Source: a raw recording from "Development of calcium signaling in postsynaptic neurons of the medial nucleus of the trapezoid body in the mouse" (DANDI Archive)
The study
The MNTB is an auditory brainstem relay of glycinergic neurons, each driven by a giant glutamatergic synapse, the calyx of Held. The authors imaged calcium in brainstem slices from mice aged one day to three weeks, spanning hearing onset at about day 12, while giving transmitter receptor agonists or trains of electrical stimuli, to ask how receptor-mediated calcium signaling changes during development.

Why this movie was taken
It is one of many recordings and was not chosen for what it shows. A slice from a female mouse at postnatal day 7 received 10 Hz electrical stimulation; 50 and 100 Hz movies exist from the same session. Stimulus times are not stored. Widefield GCaMP fluorescence brightens as calcium rises. Left: fluorescence at fixed contrast, not corrected for bleaching or motion. Right: smoothed dF/F against each pixel's running 40 s median after linear detrending (black -2.5%, dark grey none, white +7.6%); slow or sustained changes are largely removed. Paired light and dark edges suggest tissue movement; horizontal bands or uniform shifts may be optical. The clip has 97 frames, about 2 s apart, over 0 to 192.1 s, taking every second raw frame from 31 to 223 of 240, binned 4x4. Scale is not recorded; orientation may be rotated or mirrored.

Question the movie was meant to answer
Does calcium-indicator fluorescence change in the MNTB during a recording with 10 Hz stimulation, and if so when and where, as distinct from movement or optical changes?

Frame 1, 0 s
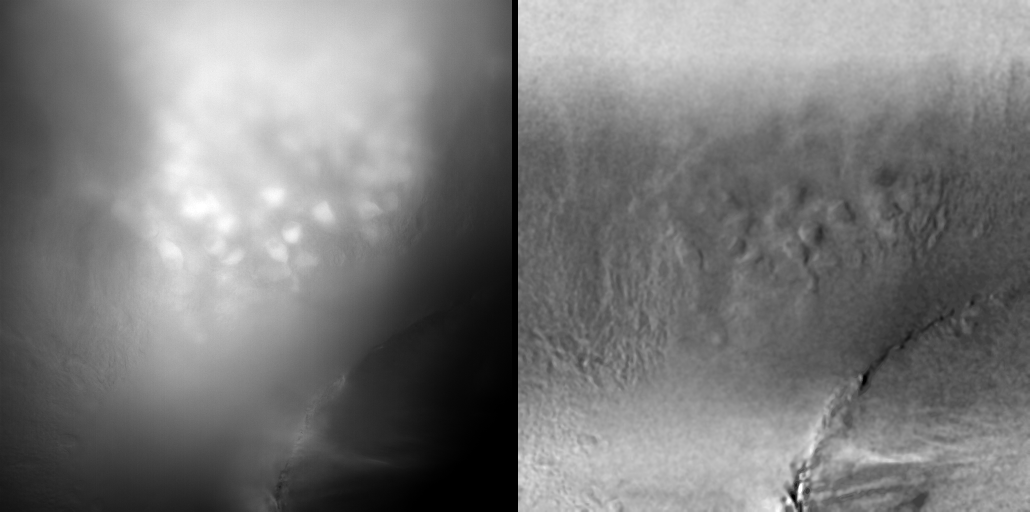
The principal neurons of the MNTB sit here as a cluster of about a dozen or more distinct GCaMP-bright somata, within a diffuse glow that is probably out-of-focus labelled cells and neuropil. Beside them, dimmer, finely streaked tissue probably contains fibre tracts, and a sharp line across the dark region may be a slice edge or tear.

From other work, each neuron at postnatal day 7 already has a calyx of Held on its soma, though hearing is still days away. A presynaptic spike releases glutamate from many sites at once; AMPA receptors depolarize the cell, and calcium can enter through voltage-gated channels, through NMDA receptors that are still abundant at this age, and through any calcium-permeable AMPA receptors. Pumps, exchangers and buffers then clear it. The 10 Hz train asks whether calcium entry outpaces clearance enough to accumulate.

No soma is clearly responding now. The brightest cells show high indicator content or resting calcium, which raw fluorescence cannot separate. In dF/F their outlines carry paired light and dark edges, as do the fibres and the sharp line, so the tissue is shifting slightly; the bright bands crossing anatomical borders are probably optical. A calcium response should instead fill whole somata.

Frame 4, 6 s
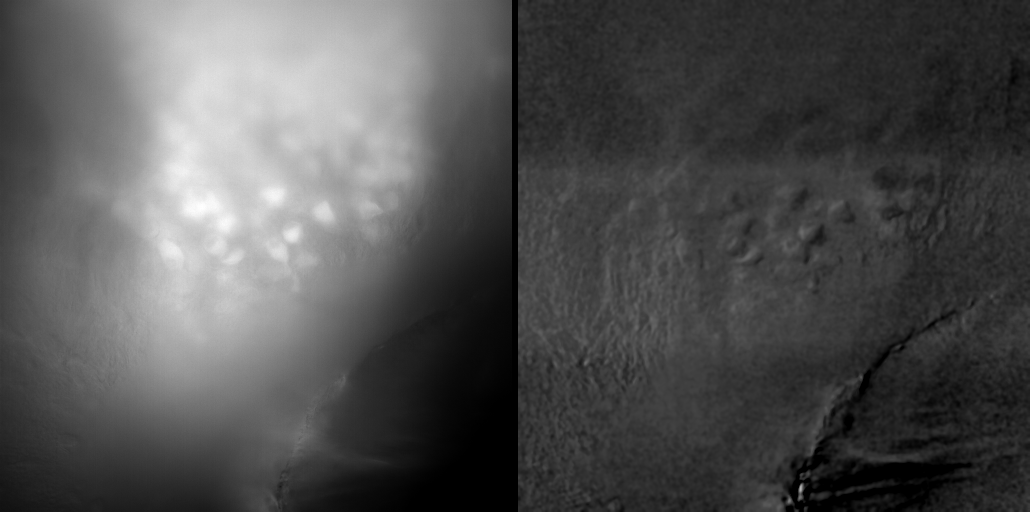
The MNTB neurons show no shared calcium response here. Between 2 and 6 s dF/F falls along two margins, in blurred cells, fibre tissue and dim tissue alike, and the bright bands vanish, while the strip with the focused somata barely changes. Raw fluorescence in the margins drops by about 4%. Cells differing in innervation and indicator content would not lose calcium along straight borders, so a change in illumination or detection is the likely cause. The somata keep the same paired light and dark edges, which fits displacement of the slice rather than calcium entry.

One soma-sized patch at the edge of the cluster, on the side nearer the sharp line's upper end, is dark across its width from 0 to 6 s. Allowing for displacement, the neuron there is already brightening slowly against its neighbours, by nearly 1% in 6 s. The dark patch therefore probably marks calcium that starts below its own running median and has begun to climb, although focus could contribute. Whether the 10 Hz train has begun is unknown.

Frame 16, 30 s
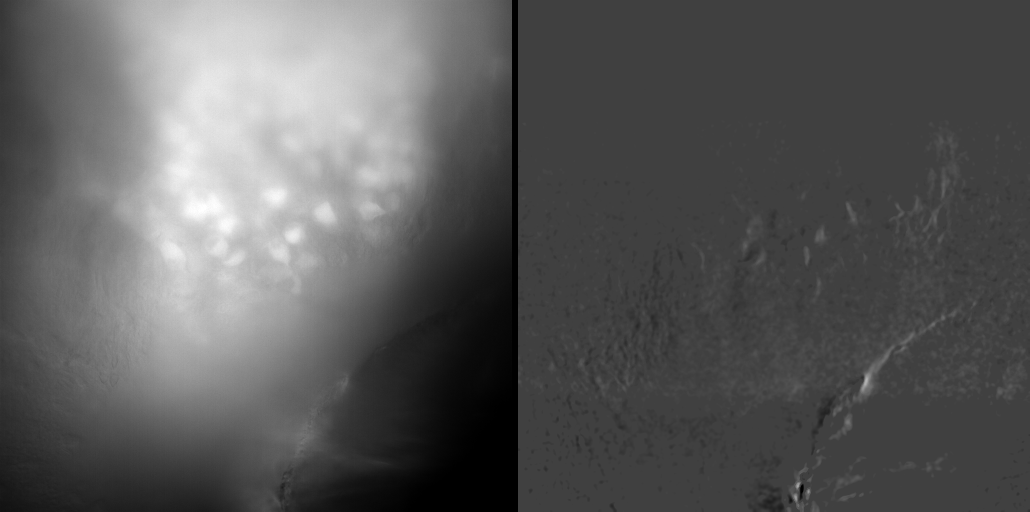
One MNTB neuron at the cluster's edge nearer the sharp line's upper end brightens on its own. Allowing for displacement, it gains about 4% against its neighbours between 0 and 26 s and then levels off, and a second cell beside it starts to follow from about 20 s. The dark soma-sized patch fades because this neuron climbs to its own median. A steady rise confined to one or two somata, with no matching dark edge, is best explained by slow calcium entry, perhaps spontaneous or from injury near the cut surface; a shared focus change would not single out these cells. No rise is shared across the cluster.

The slice is also drifting, so the displacement I called steady was not. The paired edges fade by 14 to 18 s, then return, and by 26 to 30 s much of the sharp line has turned from dark to light. The thin slivers on some somata at 30 s fit such drift.

The optical loss along both margins lasts from 6 to about 28 s and lifts by 32 s. It looks weak in dF/F only because the running median follows it, as it would follow any steady calcium change.

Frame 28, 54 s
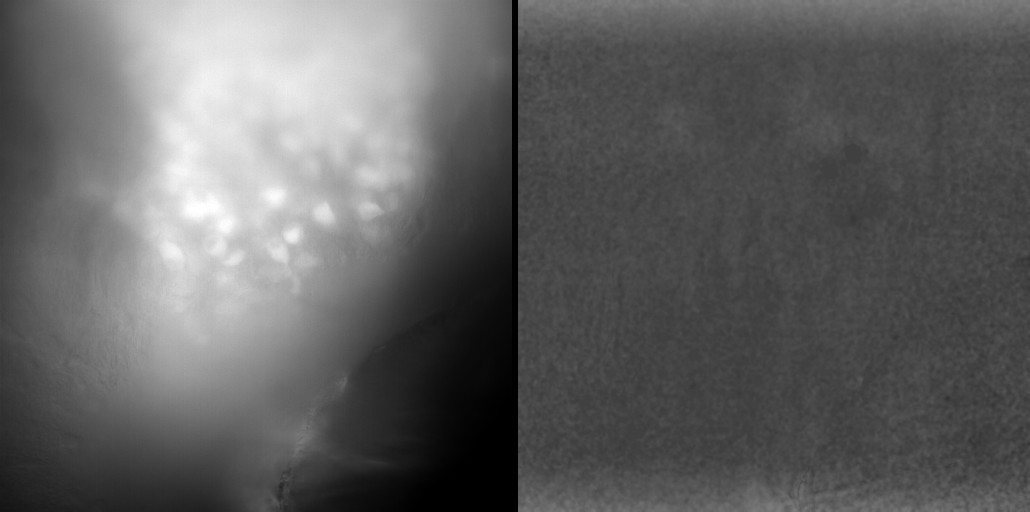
Two MNTB neurons on the side of the cluster facing the sharp line are beginning to brighten, while most others do not change. The dark patch at 50 s, wider than one soma and without paired edges, covers both of them. Its cells sit low against their own medians because they are climbing: allowing for displacement, one gains about 1% against its neighbours and the other about half that between 42 and 54 s, as the patch becomes fainter. Slow calcium entry into individual cells fits this better than a focus shift, which should affect neighbours at the same depth together. The pair at the cluster's edge that rose earlier stays bright and is only starting to fade.

The light slivers on focused somata fade after 34 s and the sharp line is almost gone by 46 s, so the slice is probably settling. The bands along two margins turn from light to dark and back to light, crossing tissue of every kind, so they are probably optical. These rises are staggered and local, so they do not look like one response to the train.

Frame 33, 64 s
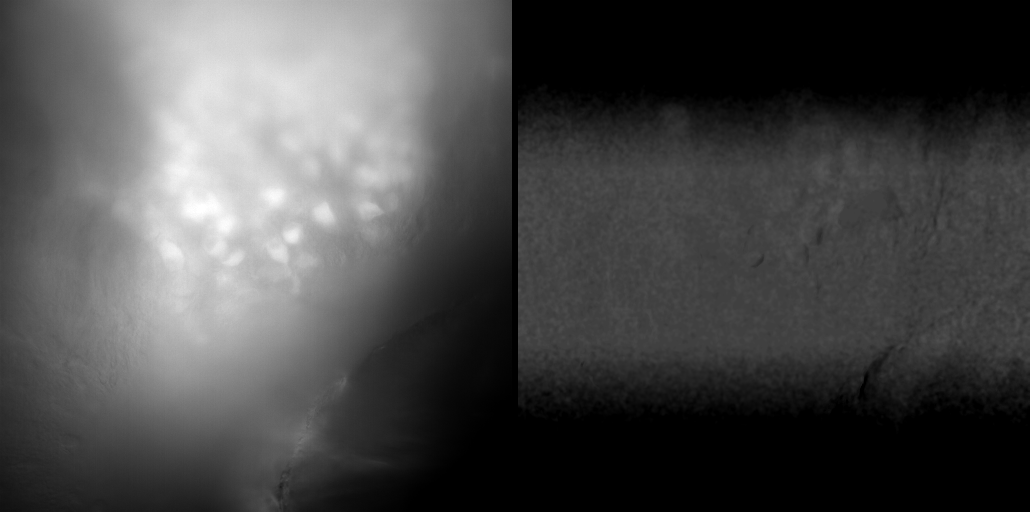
Several MNTB neurons are now gaining fluorescence one by one. Allowing for displacement, the two somata facing the sharp line, marked by the earlier dark patch, brighten by about another 1.5% against their neighbours between 54 and 64 s. A round soma-sized patch among the blurred neurons, away from the sharp line, rises more weakly and is visible from about 56 to 62 s without paired edges. Separate, cell-sized rises with no dark partner are best explained by slow calcium entry into individual neurons, whether spontaneous or from injury in the slice; focus alone would not pick out scattered cells. Most of the brightest somata do not join in.

The large loss at 64 s is almost certainly not cellular. Within one frame step dF/F falls past its lower limit in two straight-edged bands across cells, fibres and dim tissue alike, sparing the middle, and raw fluorescence there falls about 5%. Uneven exposure or illumination during camera readout would do this, and it is probably the fault that dimmed the margins in the first half-minute.

The slice also moves slightly: from 60 s the sharp line darkens and thin dark slivers appear at soma edges before the bands arrive.

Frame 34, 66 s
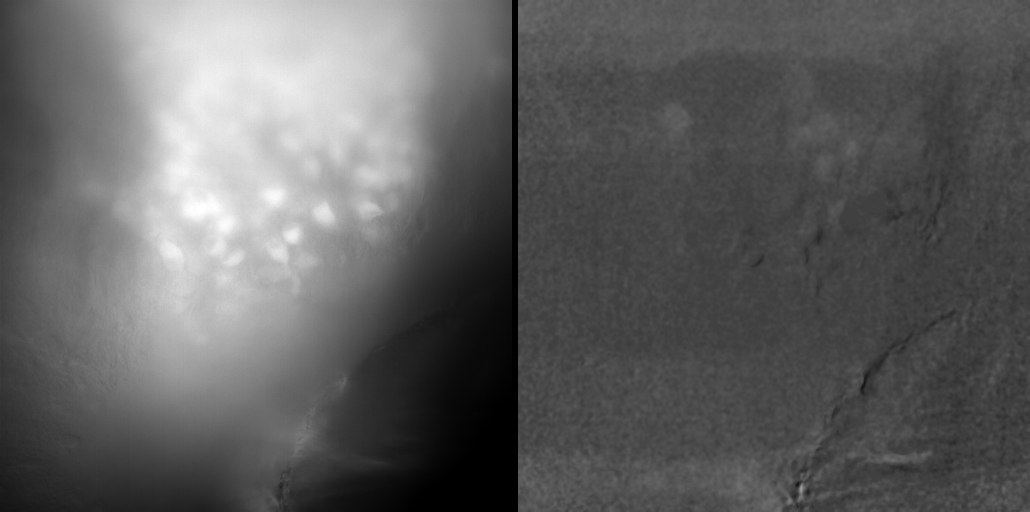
At least five MNTB neurons are now brighter than they were at 48 s, in no common order. The group of soma-sized patches nearer the sharp line, partly visible at 64 s, includes two somata that have gained over 2% against their neighbours in about 20 s, and others below them that are just starting. The round patch among the blurred neurons away from the sharp line is still bright, with another fainter one beyond the focused cells. Each patch keeps a cell's shape and has no dark partner once the displacement of the slice is allowed for. Slow calcium entry into individual neurons is therefore the best explanation. Unequal synaptic drive, spontaneous activity or injury could all produce it, and the staggered starts argue against one shared train.

The MNTB neurons did not lose calcium at 64 s: both bands recover within one frame step, which supports an optical or readout fault. The slice is still moving a little, with the sharp line dark along much of its length and slivers at soma edges, but such movement makes edges rather than filled cells.

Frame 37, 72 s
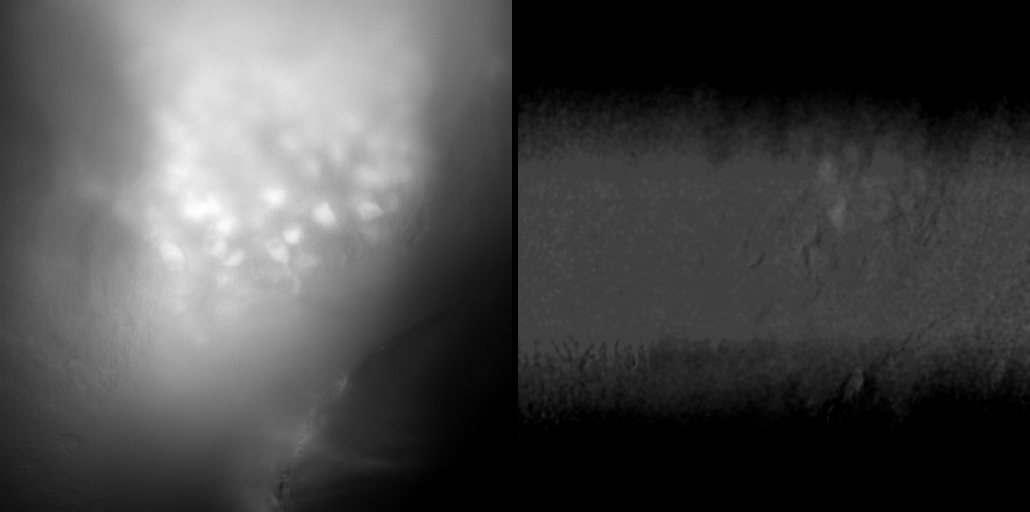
A growing set of MNTB neurons on the side of the cluster nearer the sharp line is loading with calcium, cell by cell. The two that rose first have levelled off at about 2 to 2.5% above their neighbours. The patch lower in the group, clearer by 72 s, overlaps a focused soma that gains about 2% between 60 and 74 s, and a further soma at the cluster's edge is climbing faster. These rises last tens of seconds, far longer than one synaptic event, so they suggest sustained entry or failing clearance in individual cells. Raw brightness barely appears to change because out-of-focus glow dilutes the signal. Movement leaves dark slivers on nearby somata but does not account for filled cells.

The round patch farther from the sharp line is less distinct in dF/F, but that cell has not dimmed against its surroundings; the running median is catching up with it.

The tissue-wide losses at 68 and 72 s are almost certainly not calcium. They recover at 70 s and, with 64 s, recur about every 4 s, cutting straight across cells and fibres. No response spreads through the cluster.

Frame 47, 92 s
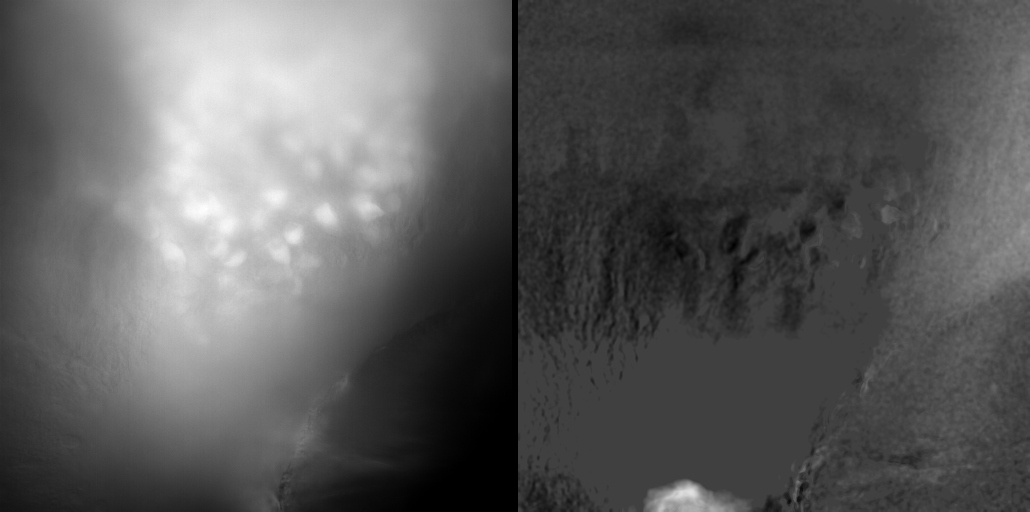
One MNTB neuron at the cluster's edge, facing the sharp line, shows the strongest cell-confined rise so far. Allowing for displacement, it gains about 6% against its neighbours between 70 and 90 s and then levels off, and the light spot on it at 92 s is part of that rise. Such a smooth climb, filling one soma, is best explained by slow calcium entry, either spontaneous or from injury. The other patches near the sharp line lose their outlines in dF/F after 78 s mainly because the running median catches up and movement overlays them; their cells stay bright. The slice does move, by about a twentieth of a soma width, and by 82 s paired edges mark many somata and the sharp line has turned light.

The band loss returns at 88 and 90 s. By 92 s, as it lifts, two new signals appear outside the focused somata. The dim tissue beside the cluster brightens broadly, by about 2%, and a round patch near the sharp line's lower end is already 8 to 9% brighter than before 88 s. No matching jump in tissue position accompanies them. Their simultaneous start suggests a common trigger, possibly the train, acting on fibres, glia or unfocused cells; stray light is an alternative.

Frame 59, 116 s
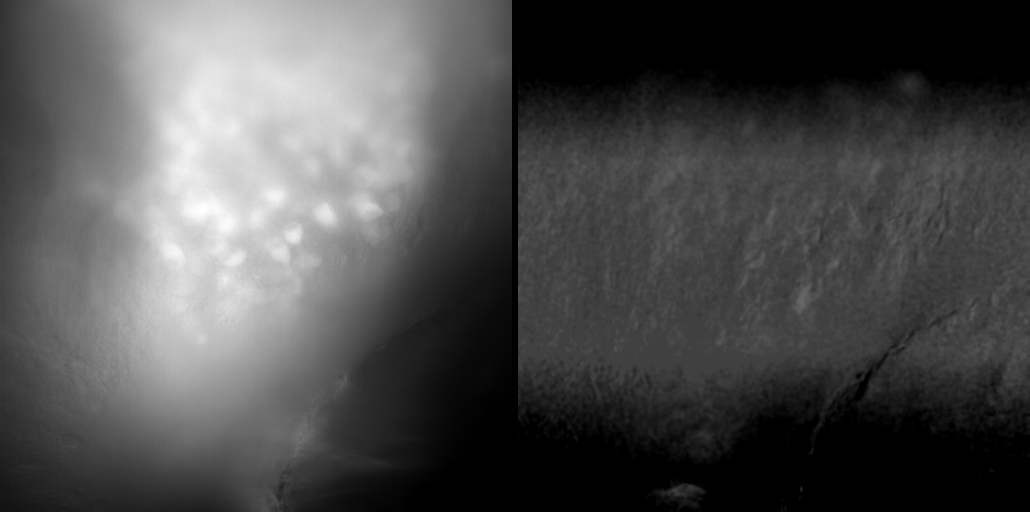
The tissue brightens widely between 92 and 96 s, in what is probably the response to the train. The focused somata and the cluster around them rise by about 2 to 3% and the dim tissue beside them by about 4%; the dim tissue falls back abruptly by 98 s and the cluster partly. Two other recordings of stimulated tissue at this age show a similar rise over a few seconds within a few seconds of this time, so the timing fits stimulation although no marker proves it. Most bright somata rise no more than the tissue around them, which suggests calcium in fibres, neuropil and unfocused cells. Injured, indicator-filled neurons elsewhere fail to join evoked activity (PMC11232372).

The strongest signal is between the cluster and the sharp line's lower end, in a zone several soma widths across. It reaches about 25% above its earlier level by 96 s and then decays slowly, still about 17% up at 112 s; its fading in dF/F is exaggerated by the running median. Sustained calcium in fibres or glia, perhaps close to the stimulating electrode, could do this, but scattered light cannot be excluded.

A few cells begin lasting rises with it: one at the cluster's edge gains about 2.5% between 92 and 102 s, and one blurred cell about 1% in 4 s. Movement edges at 104 to 110 s and the band fault at 116 s are separate.

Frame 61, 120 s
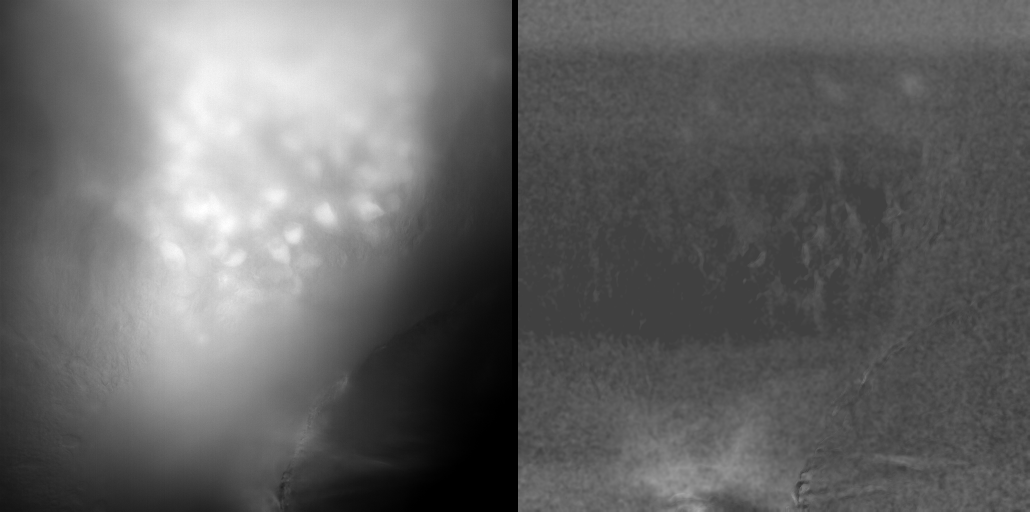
The tissue between the cluster and the sharp line's lower end is still recovering, and it does not brighten again. Against its level before 88 s it falls from about 16% up at 114 s to 13% at 120 s. Its return in dF/F only reflects the end of the exposure fault, which had hidden it, and a running median distorted by its own slow decay. Calcium being cleared slowly from fibres or glia would decline like this; the dark hollow beside it leaves room for a shadow or scattered light.

One blurred soma-sized patch on the side of the cluster away from the sharp line survives the fault. Allowing for displacement, that cell rose by about 1.5% against its neighbours between 108 and 112 s and is now fading, while the fainter patch beside it has been climbing since about 96 s. Rises confined to single cells favour calcium over a focus shift.

The focused MNTB somata carry thin crescents at 120 s and the sharp line loses contrast, so the slice is shifting again. The heavy band loss persists through 118 s, then recovers within one frame step, too abruptly and uniformly for calcium to explain.

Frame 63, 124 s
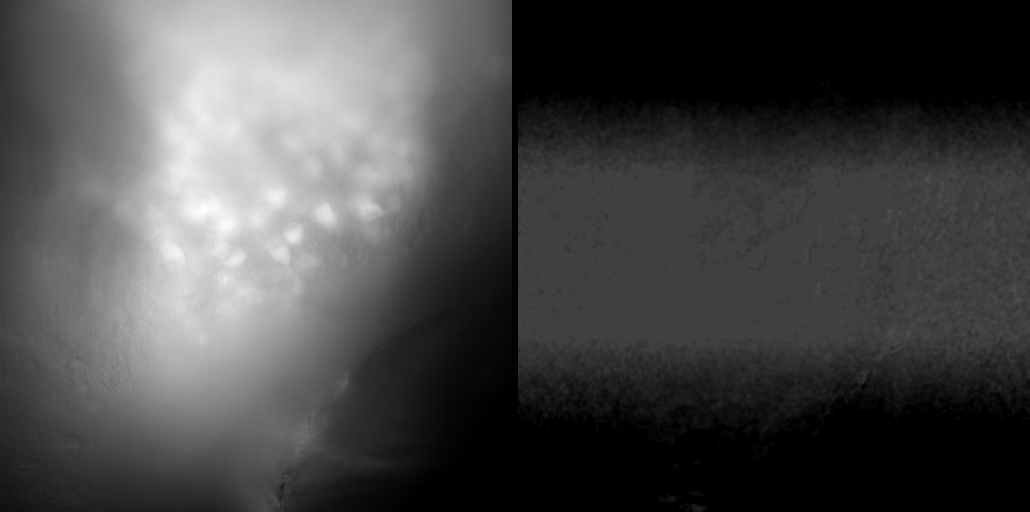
The local signals keep declining at 122 s, before the exposure fault hides them, while the focused MNTB somata show no new shared rise. The blurred soma-sized patch away from the sharp line fades, and that cell also drops against its neighbours when displacement is allowed for, as calcium being cleared would make it do. The movement crescents on focused somata shrink over the same step, so a little of the change may be focus.

The tissue near the sharp line's lower end dims slightly by 122 s but remains about 12% above its level before 88 s. This continues a smooth decay that started after 96 s, which fits slow clearance in fibres or glia and does not follow the direction of tissue movement.

At 124 s both bands drop past the lower limit and the raw image dims there, again too abruptly and broadly for calcium loss. Only a small remnant of the glow shows through, so its decay cannot be followed in that frame. The spared middle is nearly flat, with faint soma edges: no sign of a rapid, shared response there.

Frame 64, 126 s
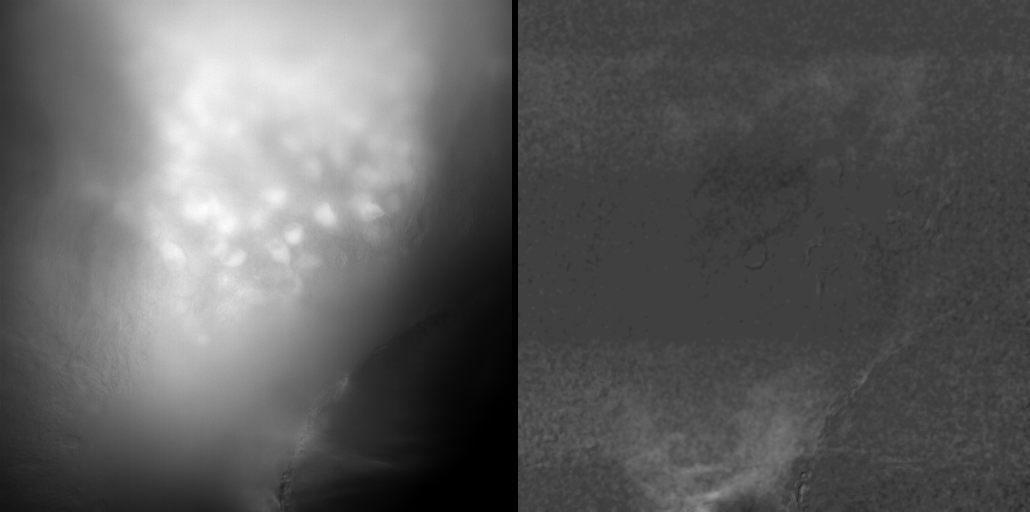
The MNTB neurons show no new shared calcium rise once the exposure fault clears at 126 s. One soma carries a dark rim, a crescent at 124 s and now nearly a complete ring, around an unchanged interior. Calcium loss should darken the whole cell, and a sideways shift should pair light with dark edges, so a small focus change is more likely. The faint dark haze over neighbouring cells may share that cause.

The tissue between the cluster and the sharp line's lower end remains about 10% brighter than before 88 s, down from 12% at 122 s. The fault interrupted the view, not the decay. The two-lobed shape with a brighter streak in dF/F shows where the signal still differs from its running median, so it need not outline any structure. Slow calcium clearance in fibres or glia fits the smooth decline, but the glow resolves into no cells and scattered light remains possible.

The weak light patches among the blurred neurons include cells that rose after 92 s and remain 1 to 2% brighter than their neighbours.

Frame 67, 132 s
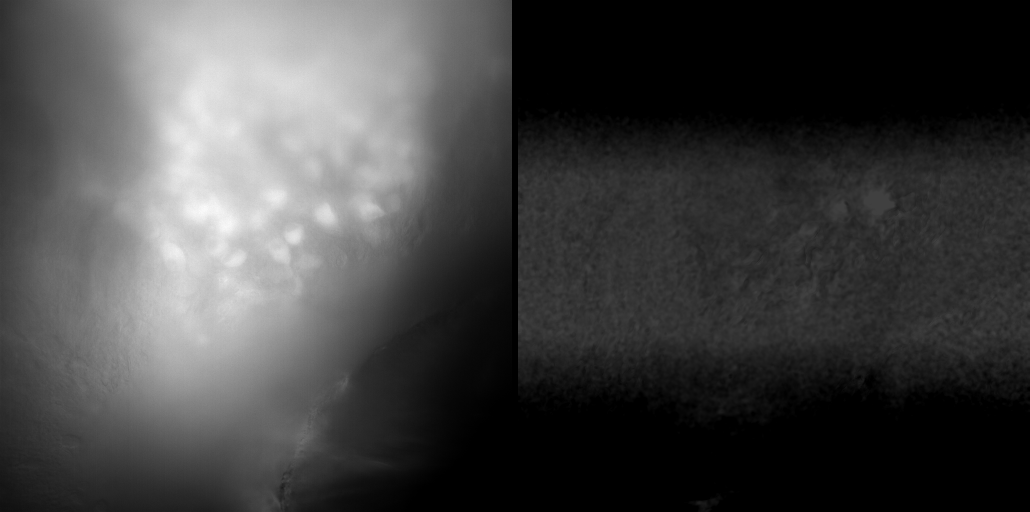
Two neighbouring MNTB neurons at the cluster's edge are recovering from earlier rises rather than holding a new one. Their patches appear as one broad area at 130 s and by 132 s as a larger and a smaller one. The larger covers the neuron whose fluorescence climbed strongly before 90 s, and the smaller another that rose earlier. Both have faded steadily since, so they sit at their own running medians while the surrounding tissue dims by about 2% between 126 and 132 s. Slow calcium clearance would produce the fading, with bleaching a possible contributor. They are not evidence of a response to the train.

Light-and-dark relief also spreads through the cluster and fibres at 130 s, so the slice is moving. The glow near the sharp line's lower end is still about 8% above its earlier level at 130 s. It looks more compact in dF/F because most of its slow decay is absorbed by the running median, so its change of shape is not good evidence for displacement. At 132 s the exposure fault hides all but a remnant.

